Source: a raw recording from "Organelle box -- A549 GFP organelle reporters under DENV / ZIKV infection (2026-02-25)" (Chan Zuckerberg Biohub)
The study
Live A549 human lung adenocarcinoma cells, each well carrying one GFP-tagged organelle marker, were filmed every 6 h on a spinning-disk confocal in two uninfected control wells, a Dengue-virus well and a Zika-virus well.

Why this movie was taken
It is one field of many in an organelle-by-virus collection, and was not chosen for what it shows. This is the Dengue-virus well, C3 (9 fields with this marker; fields may overlap). Left: GFP-tagged NCLN, a marker for endoplasmic reticulum, as a maximum projection that may not span the cells' whole depth; gamma 0.7, fixed contrast, brightest parts can saturate. Right: the same field in label-free phase, one plane, reconstructed from brightfield. No channel reports which cells are infected. Four frames, at 0, 6, 12 and 18 h after the first frame; filming began a few hours after virus was added, and the dose is not given. Scale 0.352 µm per pixel; the fluorescence is reduced in size. No correction for bleaching, drift or focus was added. Cells can move, divide or detach unseen between frames.

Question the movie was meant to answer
Do the distribution and brightness of the endoplasmic reticulum marker, and the shape and number of the cells, change over 18 h in a Dengue-virus-infected well, and if so how?

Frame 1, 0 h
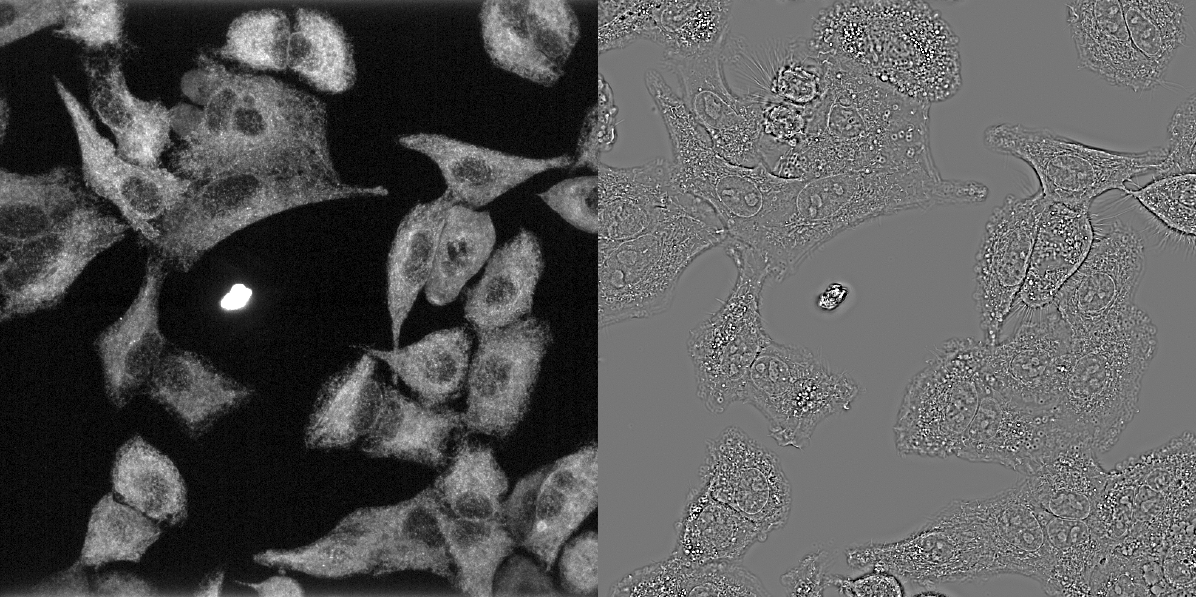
NCLN (nicalin) is a membrane protein of the endoplasmic reticulum (ER), known from other work to join a complex at the Sec61 translocon that helps make multi-spanning membrane proteins [PMC7505659]. It therefore marks the membranes where dengue virus is known to translate its polyprotein and build replication compartments by invaginating the ER. The experiment asks whether that takeover redistributes or dims the marker, and whether the cells change shape or die.

A few hours after virus was added, the ER looks broadly ordinary. NCLN fills the cytoplasm as a fine, grainy network, denser around the nuclei and thinner toward the margins, with a rim around several dark nuclei. I see no consistent juxtanuclear clump of the kind infection might produce. Brightness varies between cells, probably through differences in expression and cell thickness, so it cannot identify infected ones.

Most A549 cells are spread and attached in loose islands, some drawn into long tapered processes. The culture is still dividing: right of the gap, one thick-edged cell with retraction fibres has no nuclear rim, and NCLN is excluded from a small irregular mass at its centre, probably mitotic chromosomes. In the upper cluster two touching, equal-sized rounded cells with long retraction fibres carry dim, diffuse NCLN. They are probably newly divided sisters, though their coarse granularity would also fit dying cells. The small saturated body in the cell-free gap is probably dead-cell remains, and cannot be attributed to virus.

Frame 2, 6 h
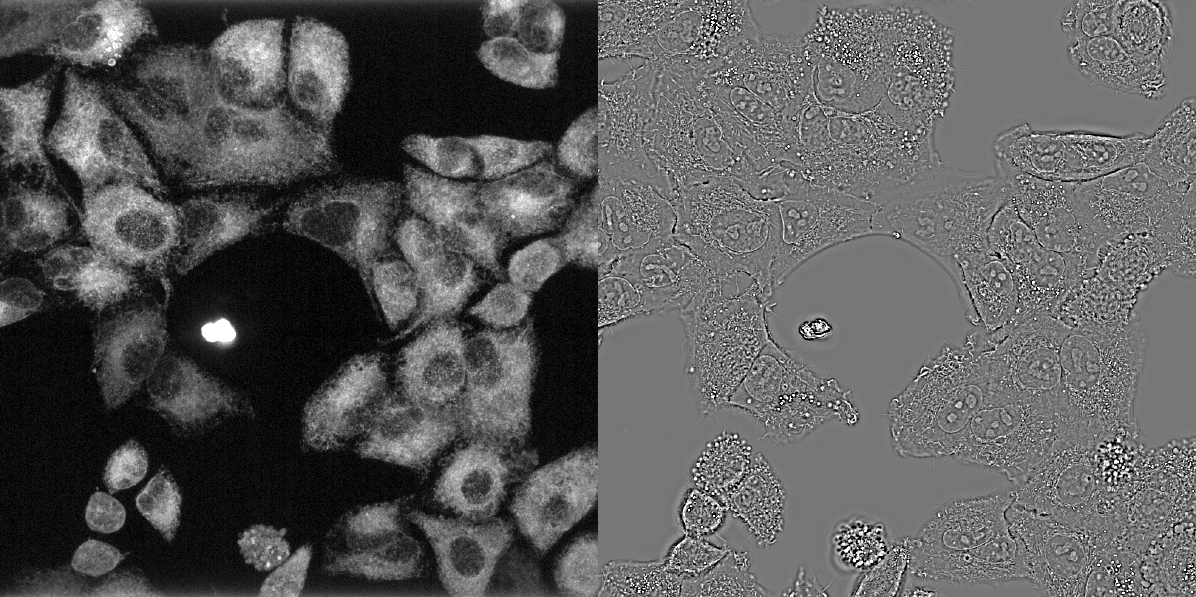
Over these 6 h the A549 population mostly behaves like a healthy, migrating and growing culture. Cells spread and move together, so the upper and right-hand islands now join across the top of the central gap along a smooth concave edge, many tapered processes have gone, and NCLN-bearing cytoplasm covers about 53% of the field instead of 46%. Division contributes: the lower-left pair has become four small cells, two of them still round, and the upper-right island has gone from two visible nuclei to three. Immigration cannot be excluded at the field edges.

NCLN still forms a grainy ER network with no general dimming. Several cells now concentrate it around or to one side of the nucleus, including one dense patch at the left of the gap and another beside an oval nucleus in the right-hand island, nearly three times brighter than that cell's surroundings. Dengue replication membranes could contribute, but thicker cell centres would look similar in projection.

Two coarsely granular rounded cells have appeared in the lower islands, one with bright NCLN spots, probably dying. The earlier rounded pair is gone, and two nuclei now lie in flat, dim cytoplasm close to where it sat, beside the two already there. The pair has therefore probably respread as daughter cells rather than died.

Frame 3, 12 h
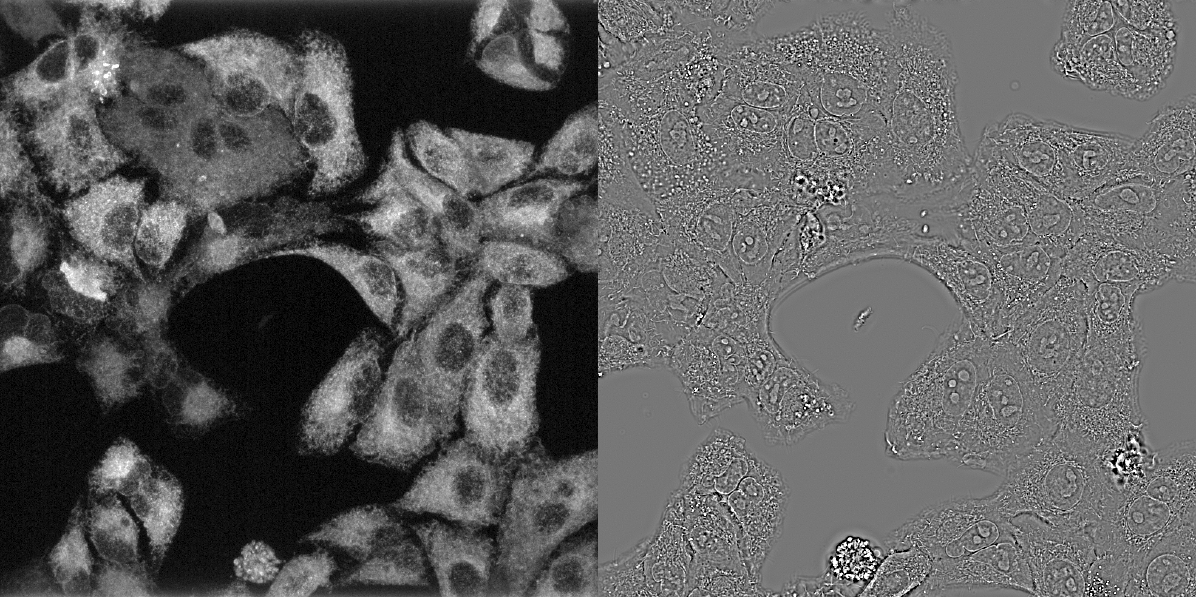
In a subset of cells, the ER is now reorganising in a way that fits dengue replication. Left of the gap, the cell that probably held the dense patch at 6 h now has a sharply bright crescent of NCLN beside its nucleus, while the rest of its cytoplasm keeps only a sparse network. Neighbours along that edge show softer juxtanuclear patches with thin peripheries, and one in the lower-left island looks similar. Flaviviruses are known to gather ER into large compartments near the nucleus, dengue included [PMC10754076], so these cells are probably infected. The crescent has no refractile counterpart, so it is unlikely to be debris, and thickness alone explains it less well. ER stress remains possible without a viral label.

Most cells right of the gap keep an even network, so the response is patchy, but the one with a dense patch beside its oval nucleus still has it, about twice as bright as its surroundings. In the upper left, one cell packs NCLN into very bright clumps within granular cytoplasm. The broad area with four nuclei, already grouped in two pairs at 6 h and without clear internal borders, has become about 17% dimmer and more uniform, perhaps as multinucleate or sister cells spread thinner.

The population stays attached, and the lower-left small cells have spread into a joined island. Coarsely granular bodies persist below and new ones lie above the gap, so death remains scattered.

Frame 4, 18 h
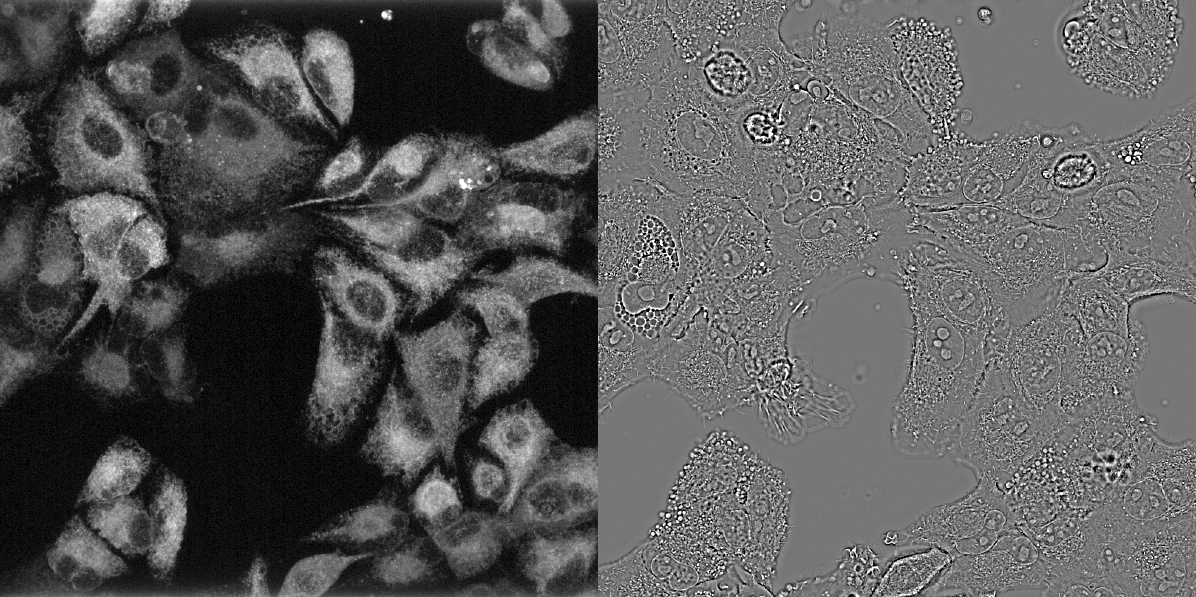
ER reorganisation now involves more of the population, as expected if dengue replication is advancing asynchronously. Right of the gap, more cells gather NCLN into a dense mass beside the nucleus or a ring around it, with sparser peripheral ER. The sharp-bordered mass beside the oval nucleus is not new: it has sat there since 6 h, so such a mass can last at least 12 h. NCLN now covers about a tenth less of the field than at 12 h although most cells remain attached, whereas in uninfected wells its area keeps growing over this interval. Retraction contributes, since some cells have narrowed or drawn out thin processes, and at the tip of the island left of the gap one has pulled back from a wrinkled fan of fibres.

The bright crescent left of the gap is no longer recognisable. Within about 12 µm of its place, a cell has filled with round vacuoles roughly 2 µm across. NCLN outlines them as a dim honeycomb and forms a softer dense mass against the indented nucleus, so this may be the crescent cell, though 6 h gaps cannot prove it. NCLN along the walls fits swollen ER, but ER squeezed between endolysosomes would look similar.

New rounded granular bodies lie among the upper cells, one coinciding with bright NCLN clumps, perhaps an engulfed corpse. NCLN brightness within cells shows no loss beyond the slight dimming of uninfected wells. Without infection labels, dengue remains a probable cause.

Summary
NCLN sits in the ER membrane, where dengue is known to make its proteins and build replication compartments, so its distribution can report ER remodelling, though not infection itself. At 0 h the ER was a grainy network filling the cytoplasm of spread A549 cells, one of them in mitosis. By 6 h the islands had joined above the central gap through migration, division had probably added cells, and some cells held denser NCLN near the nucleus. At 12 h one cell left of the gap had a sharp, bright NCLN crescent and a sparse remaining network, while most cells to the right stayed even, apart from one whose dense patch lasted from 6 to 18 h. By 18 h more right-hand cells had dense juxtanuclear masses or perinuclear rings, peripheral ER had thinned, the crescent was no longer recognisable, and a nearby cell was full of vacuoles. Asynchronous infection would explain this patchy spread, but ER stress, retraction and thicker cell centres could contribute. Rounded granular bodies, probably dying cells or remains, stayed scattered, and most cells remained attached.

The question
Largely answered for this field; the cause only in part. NCLN moves from fairly even networks (0 h) to juxtanuclear concentration in a subset of cells: the share of the ER area at least 1.6 times brighter than its surroundings rises from about 1% to 2.5% at 6 h and 3.3% at 18 h. Two other fields of the dengue well rise likewise, to 2.5% and 5%, while three fields from the two uninfected wells end at or below about 1%. Perinuclear ER gathering is known for dengue and Zika [PMC10754076], so infection is the likely cause, but infected cells are unmarked and there is only one dengue well. Mean NCLN brightness falls about 12% over 18 h here, against 9–14% in the controls, so this field shows no infection-specific loss. NCLN-covered area grows from 46% to 62% of the field by 12 h, then falls to about 54%; it stalls or falls in the other two dengue fields but keeps rising in the controls. Cells spread and join by 6 h, and some are narrower by 18 h. Cell number appears higher at 6 h than at 0 h, with no mass detachment later, but movement across the field edges prevents a firm count.

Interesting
1. One cell left of the gap is packed with round vacuoles at 18 h, outlined by NCLN and surrounding a dense NCLN mass beside an indented nucleus. A similar cell appears at 18 h in another field of the dengue well, and none is obvious in three uninfected fields. They could be swollen ER, as in the paraptosis-like death reported for Zika [PMC6971992], or endolysosomes. The vacuoles are clear; their origin is uncertain. Test with luminal ER and LAMP1 markers plus dengue NS3 staining.

2. A broad, dim area holds four nuclei in two pairs, with no visible internal borders, at 6 and 12 h. At 0 h two nuclei and a rounded, probably newly divided pair of cells lay there, so it may be two pairs of sisters, binucleate cells after failed cytokinesis, or overlapping thin cells. Confidence is low to moderate. Test with a membrane dye, z-stacks and imaging every few minutes, comparing frequencies in control wells.

3. A granular body coincides with bright NCLN clumps among the upper right-hand cells at 18 h. Neighbours may engulf dying cells, which could affect viral spread, but the body may simply lie on top. Confidence is low. Test with z-stacks, a pH-sensitive corpse label and viral-antigen staining.

